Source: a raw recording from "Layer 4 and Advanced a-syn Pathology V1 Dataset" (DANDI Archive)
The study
The authors injected alpha-synuclein preformed fibrils, which seed Lewy-like aggregates, into mouse primary visual cortex (V1) and imaged neuronal calcium in vivo. One arm covers layer 4 (Scnn1a-Cre:GCaMP8s mice, 3-6 months after injection), the other advanced pathology (Thy1-jRGECO1a mice, 11-13 months).

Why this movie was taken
It is one of many runs in the advanced arm: live Thy1-jRGECO1a mouse 1232, V1, 12 months after injection. The file does not say whether it received fibrils or was a control. The run is labelled DG, read as drifting gratings; stimulus times are not stored. jRGECO1a, a red calcium indicator in excitatory neurons, brightens when they fire; it does not label aggregates. Left: two-photon fluorescence, fixed contrast. Right: same field, rise above each pixel's 30th percentile in this clip, 0% (black) to +40% (white); fine speckle is noise, embossed edges are tissue motion. The clip is a 59.6 s excerpt (raw frames 564-1163 of 1500, acquired at 10 Hz), four raw frames averaged per movie frame (0.4 s), rigidly aligned (shifts up to 8 px) and smoothed in time and space, so brief or faint events may be blurred. Scale and depth not recorded; bleaching not corrected; orientation may be rotated or mirrored.

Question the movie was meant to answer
What calcium activity, if any, do excitatory neurons in this field show during the visual stimulation run, where and when?

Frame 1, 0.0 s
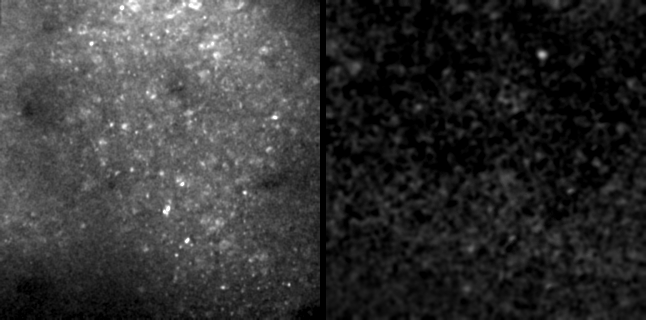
This is the primary visual cortex of a live mouse, where excitatory neurons carry jRGECO1a. When such a neuron spikes, voltage-gated channels admit calcium, the indicator binds it and brightens, and fluorescence falls as pumps and buffers clear the calcium. In Thy1-jRGECO1a mice the V1 response halves within about 0.11-0.18 s of its last peak [PMC6181368], so in this time-smoothed clip a fade lasting about a second reflects smoothing or continued spiking more than clearance. In healthy V1, drifting gratings drive orientation-tuned subsets of cells, so responses are usually sparse and change with the stimulus. The study asks whether advanced alpha-synuclein pathology alters this activity, but this animal's treatment is unknown and aggregates are unlabelled.

At this moment the population is mostly quiet. One compact, soma-sized spot in the upper right stands clearly above its own baseline. It coincides with a ring-shaped body in the fluorescence view, as expected for a soma whose nucleus excludes the indicator, so it is probably a neuron that has just fired. Elsewhere the change map holds mainly noise, with a few weak spots too faint to call.

The resting fluorescence shows dim cell bodies in diffuse neuropil, plus many small, intense puncta. Most puncta show no matching rise, so their brightness is not evidence of firing; jRGECO1a that no longer responds to calcium accumulates in lysosomes [PMC4846379], including in Thy1 lines [PMC6181368], a likely explanation here. The dark patches are probably vessels or their shadows, where signals would be harder to detect.

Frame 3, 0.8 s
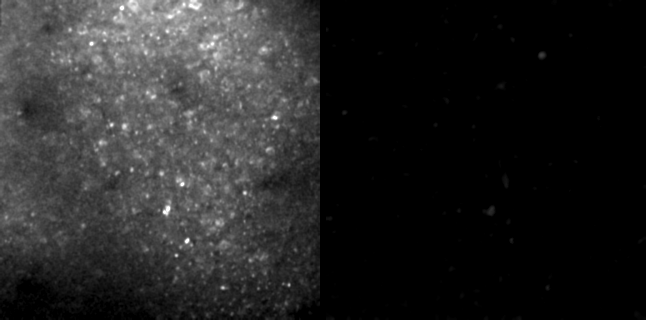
The neuron that stood out at the start is now returning toward rest. Its signal stays strong at 0.4 s and is clearly weaker by 0.8 s, while its position holds. This fits a brief burst followed by calcium leaving the indicator, but the averaging in time spreads even a short transient over about a second, so the speed of clearance cannot be read here, and the onset was not captured.

No other cell convincingly takes over. Two faint patches in the lower middle of the field persist or emerge, but they lie on some of the brightest puncta, where slight tissue movement could produce a small apparent rise, so I would not call them firing.

The weak elevation across the whole field also disappears: fluorescence between the cells falls by about 7% in 0.8 s. A change in noise alone would not lower the average this much. A shared drop in neuropil calcium is plausible, though a small focus shift could add to it. Without stimulus times, this quiet cannot be assigned to a gap between gratings.

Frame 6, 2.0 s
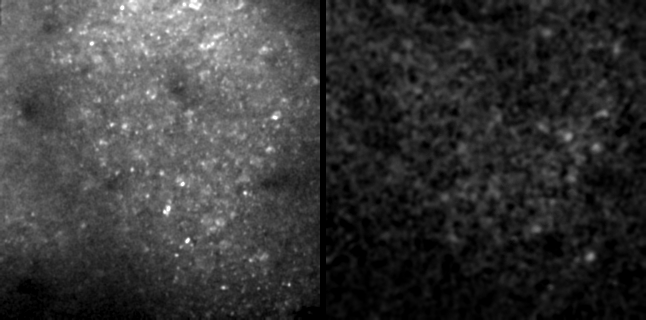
The local network has probably moved from quiet into a weak, shared rise in activity. From 1.2 s the diffuse signal between cell bodies climbs across most of the field, and by 1.6 s a few soma-sized spots stand above it. They lie mainly on the right side, and several hold their positions through 2.0 s, including one near the lower right that overlies a dim cell body. These are probably neurons firing modestly, with axons and dendrites adding the neuropil component. The cell that was active at the start has no comparable rise now, so a different subset is engaged.

A grating onset could recruit cells this way, but so could a change in arousal or spontaneous activity. The return of the broad elevation together with persistent spots makes a neural source more plausible than first-frame noise alone. A focus shift remains possible, because it can also brighten the whole field, and one spot sits on a bright punctum, which makes it less trustworthy.

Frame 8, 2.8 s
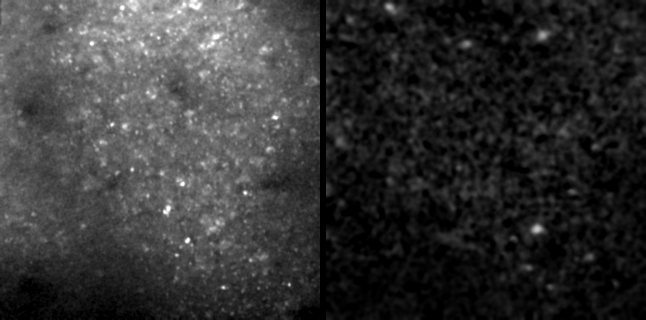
Activity passes from one small set of neurons to another while the shared rise partly subsides. The cells that stood out on the right side dim by 2.4 s and have nearly returned to rest by 2.8 s, including the one near the lower right, which fits brief firing that has ended. The diffuse neuropil signal falls too, but only from about 6% to 4% above its usual low level, so the local axons and dendrites have probably not gone quiet.

Meanwhile, a soma-sized spot in the lower right-centre, faint at 2.0 s, strengthens over both steps without moving. It lies among dim cell bodies, so it is probably a neuron still firing or only just past its peak. Three spots near the top also grow; the brightest overlies a cluster of intense puncta that brightens too, making it less certain.

Such a handover could reflect differently tuned cells following the grating, or spontaneous activity. A slight focus shift could also dim some cells and brighten others, but the stepwise growth at fixed positions favours calcium.

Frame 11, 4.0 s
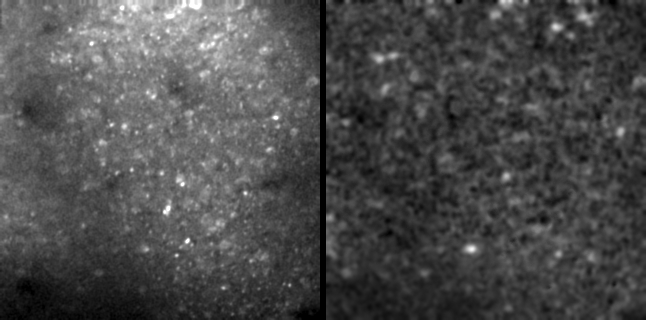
Another handover takes place as the shared rise returns. The neuron in the lower right-centre reaches its maximum at 3.2 s, stays strong at 3.6 s and is almost gone at 4.0 s, so it was still rising at the last note. As it fades, a cell in the lower middle climbs from a trace at 3.2 s to the strongest isolated signal at 4.0 s. A dim body becomes visible there in the fluorescence view, so this neuron has probably just fired. The three spots near the top fade, while smaller ones emerge toward the centre and right side.

The neuropil rises over the same second, consistent with renewed network drive from a grating or arousal. However, even the dim lower margin brightens, and dark patches beside the fading cell suggest slight tissue movement. A focus shift could therefore contribute to the broad rise and to that cell's abrupt loss. The new cluster near the upper edge, amid bright puncta, is particularly uncertain.

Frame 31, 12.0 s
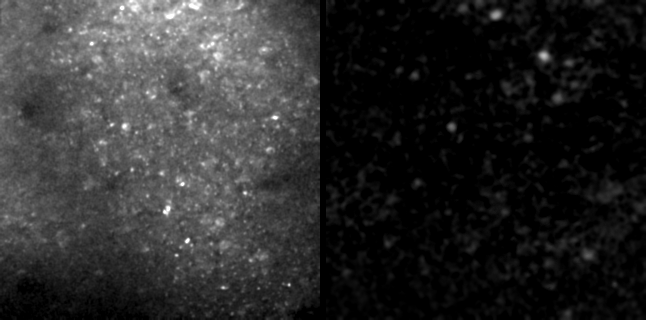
The network passes through two shared rises separated by a marked lull, with different cells prominent in turn. As the signal near 4 s subsides, the lower right-centre neuron brightens again at 4.8-5.2 s, so it has not simply finished firing. A right-side neuron then becomes one of the strongest signals so far at 6.8 s, just before the neuropil peaks near 7.2 s, and a cell near the top follows at 7.6-8.0 s.

By 8.8 s almost nothing exceeds baseline, and the neuropil lies about 10% below its usual low level. The intense puncta keep their contrast against their surroundings, which favours a real fall in neuropil calcium over dimmer illumination or defocus.

From 10.0 s the signal returns, patchily at first, with the lower margin lagging. A neuron left of centre is strongest at 10.4-10.8 s, brightening in the fluorescence view too, then fades over about a second. Others on the right side and lower left peak around 11 s and dim afterwards.

By 12.0 s the shared signal has largely collapsed, yet a cell in the upper right, weak at 11.6 s, strengthens. Its ring-shaped body brightens, and it is the cell that was active at 0.0 s, so renewed firing is likely. The spot at the top edge lies among bright puncta, so it is less certain. Whether gratings or arousal paced this sequence remains unknown.

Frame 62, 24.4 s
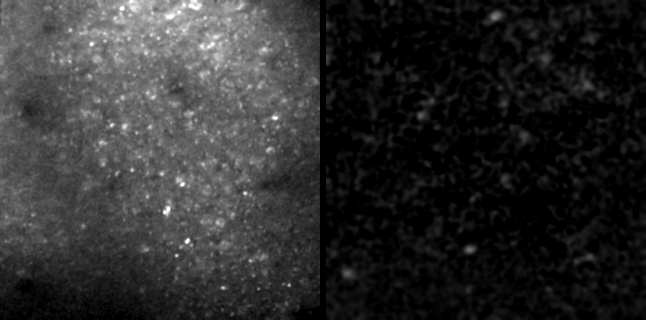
The network runs through three shared rises separated by lulls, recruiting different cells in each. Near 13.6-14.0 s a cluster of small spots in the lower right-centre and a right-side cell brighten together amid locally raised neuropil, suggesting shared local drive. In the next rise, the lower right-centre neuron seen at 3.2 s peaks again at 18.4 s, in the same place, while the neuropil climbs until 19.6 s.

By 20.8 s almost everything lies below baseline, but the puncta have not lost contrast, so the lull is not simply dimming or defocus. By 21.6 s a neuron near the right side stands out, at the site that was bright at 6.8 s, and its body brightens in fluorescence; it stays strong at 22.0 s and fades at 22.4 s, so repeated firing is likely. A second spot nearby is less certain because motion-like streaks lie beside it.

As the neuropil climbs, a cell left of centre brightens at 22.8 s and peaks near 23.2 s, with its body brightening too, then is almost gone by 24.0 s. Its signal falls relative to its surroundings as well, so this is a local loss and not only the shared collapse.

Two modest spots, lower left and lower middle, persist from 24.0 to 24.4 s and are probably weakly active cells. Recovery again lags at the lower margin. Gratings and arousal remain possible pacemakers, with some contribution from movement.

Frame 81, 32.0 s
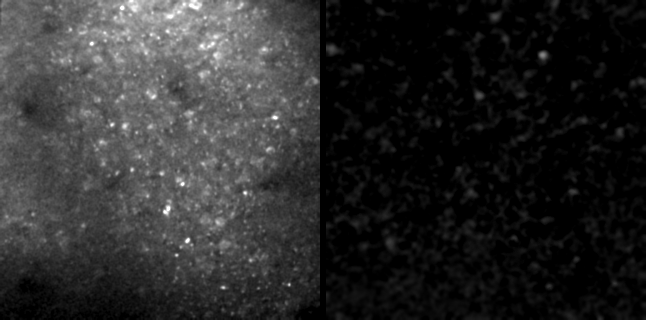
The network passes through two more shared rises, and one neuron appears to join repeatedly. In the first, near 26.4 s, a right-side cell, a lower-right cell and one in the upper right brighten together with the neuropil. As this subsides, the ring-shaped upper-right cell and another nearer the centre peak at 28.0 s and fade through 28.8 s while the rest of the field is below baseline, so both had probably just fired.

Neuropil signal then returns as a broad band across the middle by 29.6 s and reaches the top by 30.4 s. The band's nearly horizontal edges suggest that movement or a change during the scan contributes, although the puncta neither dim nor blur.

Different neurons follow different courses within this rise. One left of centre is already fading at 30.0 s, whereas a right-side cell and a lower-left cell peak near 30.4 s, their bodies brightening too. By 31.6 s the right-side cell is nearly at rest, but the lower-left cell still holds over a third of its peak after more than two seconds above baseline, which suggests sustained or repeated spiking. As the shared signal collapses, the upper-right cell, faint at 31.6 s, strengthens again at 32.0 s in the same place.

This cell has brightened near 0, 8, 12, 20.4, 24, 28 and now 32 s, each time as the shared signal falls. Such timing suggests a response late in a regular cycle, perhaps at grating offset, though recurrent movement of the tissue could mimic it.

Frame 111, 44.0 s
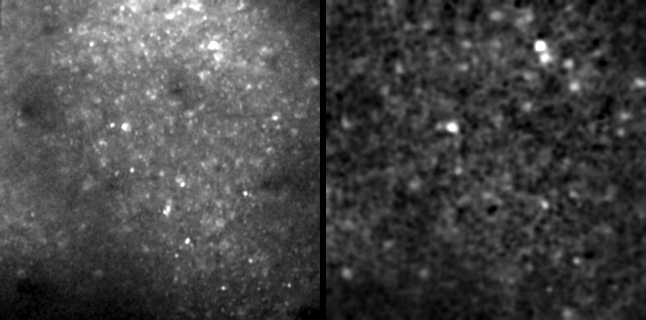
The network runs through three more shared rises, with different neurons prominent in each and increasing tissue movement. Near 34.8 s a cell left of centre and the right-side cell join the first rise; a spot near the top edge follows at 36.0-36.4 s as the field quietens.

At 40.0 s several cells across the upper half stand out amid raised neuropil; most fade by 40.8 s as the field sinks into a lull. From 38.8 to 40.4 s, however, the puncta smear and lose about a tenth of their contrast, so a shift or defocus probably reveals some of these cells. One upper-left neuron behaves differently: it is raised from about 37.6 s until after 43 s, weakening and recovering within that time, so it probably spiked repeatedly. Two right-side spots also strengthen near 42.4 s.

At 43.2 s round dark patches appear and the puncta blur again as the shared signal climbs, so movement contributes to this rise. By 43.6 s an upper-right cell overlying bright puncta has brightened sharply, and by 44.0 s its close neighbour has joined it. The neighbour is the ring-shaped cell that was active at 32.0 s. A neuron left of centre climbs from a faint spot to a strong signal. The bodies brighten in fluorescence as most patches disappear, so firing is likely.

The rhythm could reflect grating presentations, but arousal or periodic movement remains possible.

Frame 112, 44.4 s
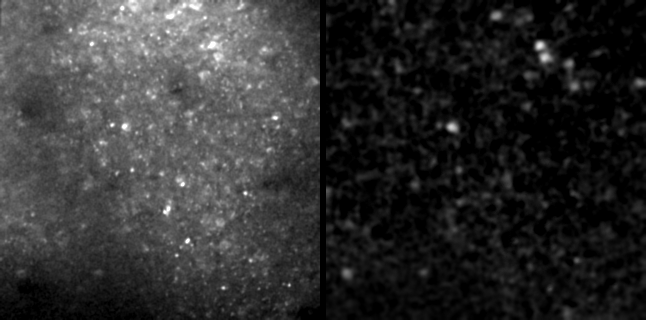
The shared rise has collapsed within 0.4 s, while the neurons it recruited keep most of their local calcium signal. The neuropil falls by about 8%, yet the two upper-right neighbours and the cell left of centre still stand out in place. They look dimmer mainly because the background has dropped: measured against their surroundings they lose little, although display saturation at 44.0 s hides the true peaks. The two neighbours are now nearly equal, as expected if the later one is at an earlier stage of its decay. With the fast decay known for jRGECO1a in Thy1 mice, signals that persist like this suggest the cells spiked until shortly before, or are still spiking, though smoothing in time also carries them over.

Weaker spots on the right side and at the lower left also persist, so they are probably modestly active cells rather than noise. The puncta regain their contrast during the fall, so a return of the imaging plane contributes to it alongside any neuropil quieting. Cells outlasting it support a separate, local calcium signal.

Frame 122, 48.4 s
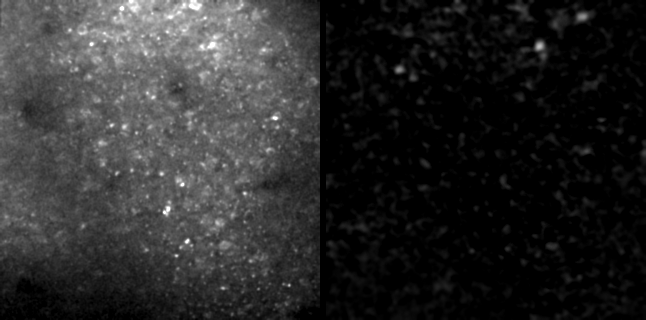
The network completes another cycle of about four seconds with a changing cast of neurons. By 45.2 s the previous set has faded, and a cell near the right edge is already strong. It peaks around 45.6 s, with its body appearing in fluorescence, and is nearly gone by 46.4 s, as expected from a brief burst and calcium clearance. An upper-left cell follows a similar course.

The neuropil signal starts on the right side and covers most of the field by 47.2 s. Its sharp upper limit and a streak beside a dark patch, probably a vessel, point to some tissue or focus movement. A lower-right neuron and one near the top left, whose ring-like body fits nucleus-excluded jRGECO1a, outlast the neuropil's early fall.

By 48.4 s the shared signal has collapsed, yet the first of the upper-right pair is bright again without its partner matching it. Repeated firing is likely, perhaps to a recurring grating, but it overlies bright puncta, so cyclic movement could contribute.

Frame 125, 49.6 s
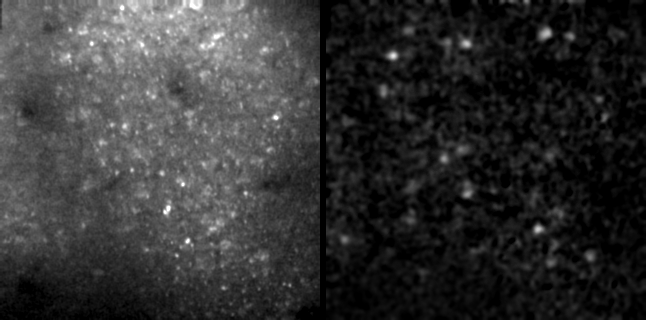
The network leaves a brief lull and begins another weak rise, but the tissue itself also moves. By 48.8 s the upper-right cell has lost more than half its signal, a fall that calcium leaving the fast Thy1-jRGECO1a indicator could explain alone. By 49.2 s the fluorescence texture has changed: many fine puncta weaken and a thin dark line, perhaps a vessel, appears left of centre, as expected if the imaging plane shifts.

From 49.2 to 49.6 s that view stays similar while several soma-sized spots strengthen in place: one in the upper left, where a bright body is now visible, one near the top centre, a few around the centre and one lower right. Their uneven growth makes modest firing likely. The upper-left and upper-right spots lie more than a soma's width from those at 48.4 s, far more than the residual drift of the tissue, so they are different neurons, though the plane shift may have helped to reveal them.

This strengthens the concern that movement contributed to earlier handovers, whether or not gratings also drove them.

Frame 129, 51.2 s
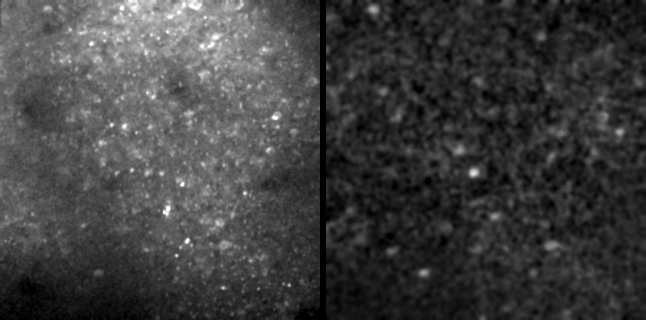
Activity passes to a new set of neurons just as the shared signal strengthens. The lower-right neuron reaches a peak around 50.0-50.4 s while its surroundings stay dark, so it probably fired locally. It then drops steeply by 50.8 s and is almost gone at 51.2 s. The cells near the top fade more gradually.

Meanwhile, a neuron just below the centre climbs from a trace at 50.4 s to the strongest signal at 51.2 s, with a bright body appearing there in fluorescence. A lower-middle cell, over a dim body already visible, also brightens from 50.4 s and persists, making modest firing likely. The neuropil, only slightly raised until then, climbs clearly from 50.8 s.

The fluorescence texture changes again from 50.4 s, and the dark line left of centre fades, suggesting another shift in imaging plane. That could have hastened the lower-right cell's loss and revealed some newcomers, but the progressive growth of the central cell still favours calcium.

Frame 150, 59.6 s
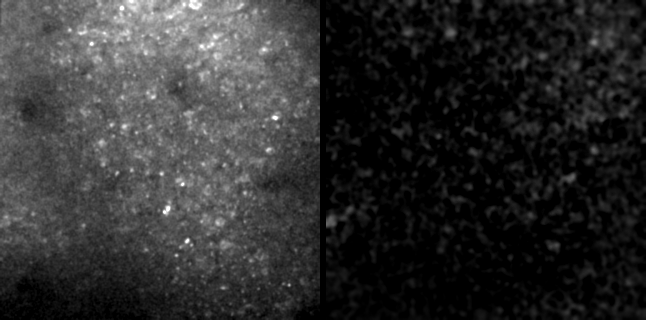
The network completes two more cycles of about four seconds, again with different neurons prominent in turn. The first rise ends in a deep lull at 52.8-53.6 s. A right-side neuron then gives the strongest signal of this period at 54.4 s, its body brightening in fluorescence, with two lower-left cells, before the neuropil peaks near 54.8 s. The central cell from 51.2 s is silent by 55.6 s, and by 56.8 s almost everything lies below baseline.

From 57.2 s a neuron in the upper left and one in the upper right appear before most of the neuropil, which favours local firing. The upper-right cell holds for about two seconds, suggesting sustained or repeated spiking. A cell near the top edge and a lower-left spot are strong at 58.4 s and nearly gone by 59.2 s, while a right-side cell is strongest at 58.8-59.2 s.

By 59.6 s the shared signal has collapsed, leaving a weak remnant at upper right. Dark rounded patches and altered fluorescence texture again indicate tissue movement. The clip therefore supports sparse, shifting calcium activity on a regular cycle that probably follows the gratings, but without stimulus times it cannot prove this, exclude movement locked to the stimulus, or link the activity to pathology.

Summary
Excitatory neurons in V1 report firing through jRGECO1a: spikes admit calcium, the indicator brightens, then clearance returns it to baseline. Here, small changing subsets of cells probably fired against a weak signal shared by most of the field, which swings by about 10% on average with a period of 4.0 s.

Cells joined at different phases. A lower right-centre cell peaked at 3.2, 18.4 and 50.0 s. A right-side cell followed many shared rises, clearest at about 10-15 s and 23-35 s, and again near 55 and 59 s. A ring-shaped upper-right cell fired later, as the shared signal fell, at 0, 8, 12, 20.4, 24, 28, 32, 40 and 44 s. Other strong events came at 6.8 and 21.6 s at one right-side site and at 54.4 s at a site close by. Most events faded within one to two seconds. Thy1-jRGECO1a responses halve in about 0.15 s [PMC6181368], so this time course mostly reflects smoothing in time and continued spiking. Tissue or focus movement contaminates some rises and handovers, most at 39-40 and 43-44 s.

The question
The movie answers this partly. It shows sparse, brief, probable calcium events in scattered cells, mostly across the upper, central and right parts of the field and few at its dim lower margin. The best evidence is compact signals that grow in place, with a body brightening in fluorescence: 2.8-3.6, 6.4-7.2, 21.6-22.4, 23.2, 45.2-46.0 and 54.4 s. The broad rise is unlikely to be a change in illumination: neuropil brightens while the intense puncta, which resemble lysosomal indicator, gain no contrast as they would if the whole image brightened. Neuropil calcium is the likelier source, although movement adds to it at times. The same 4 s period appears in five other grating runs, from this mouse and two others, weakly in two of them. A fixed trial timing is therefore more likely than arousal or breathing, but without stimulus times the link to gratings is inferred, and movement locked to the stimulus cannot be excluded. One animal of unknown treatment cannot show an effect of pathology.

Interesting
1. The 4.0 s rhythm probably reflects regular grating presentation, since it recurs across mice and sessions while plane changes in this clip show no clear 4 s peak. Confidence is moderate. In other work, mouse V1 neuropil responds to gratings more reliably than neighbouring cell bodies [PMC5519560]. Stimulus timestamps, pupil and locomotion records, and a calcium-insensitive reference fluorophore would settle it.

2. The cells recruited change from cycle to cycle, with no order that repeats after a fixed number of cycles. The right-side cell, for example, is weak near 19 s and at 37-50 s. Differently tuned cells could be following grating directions shown in shuffled order. Confidence is low to moderate, because plane shifts also change which cells are visible. Sorting trials by direction, with volumetric imaging, would test it.

3. The ring-shaped upper-right cell brightens about 1.2 s after the shared signal peaks, in most cycles. One neuron may fire at grating offset or respond late. Confidence is moderate for the timing, which holds over about ten events in one place, and low for the cause. Averaging its unsmoothed trace around stimulus onset and offset, with axial-motion controls, would test this.

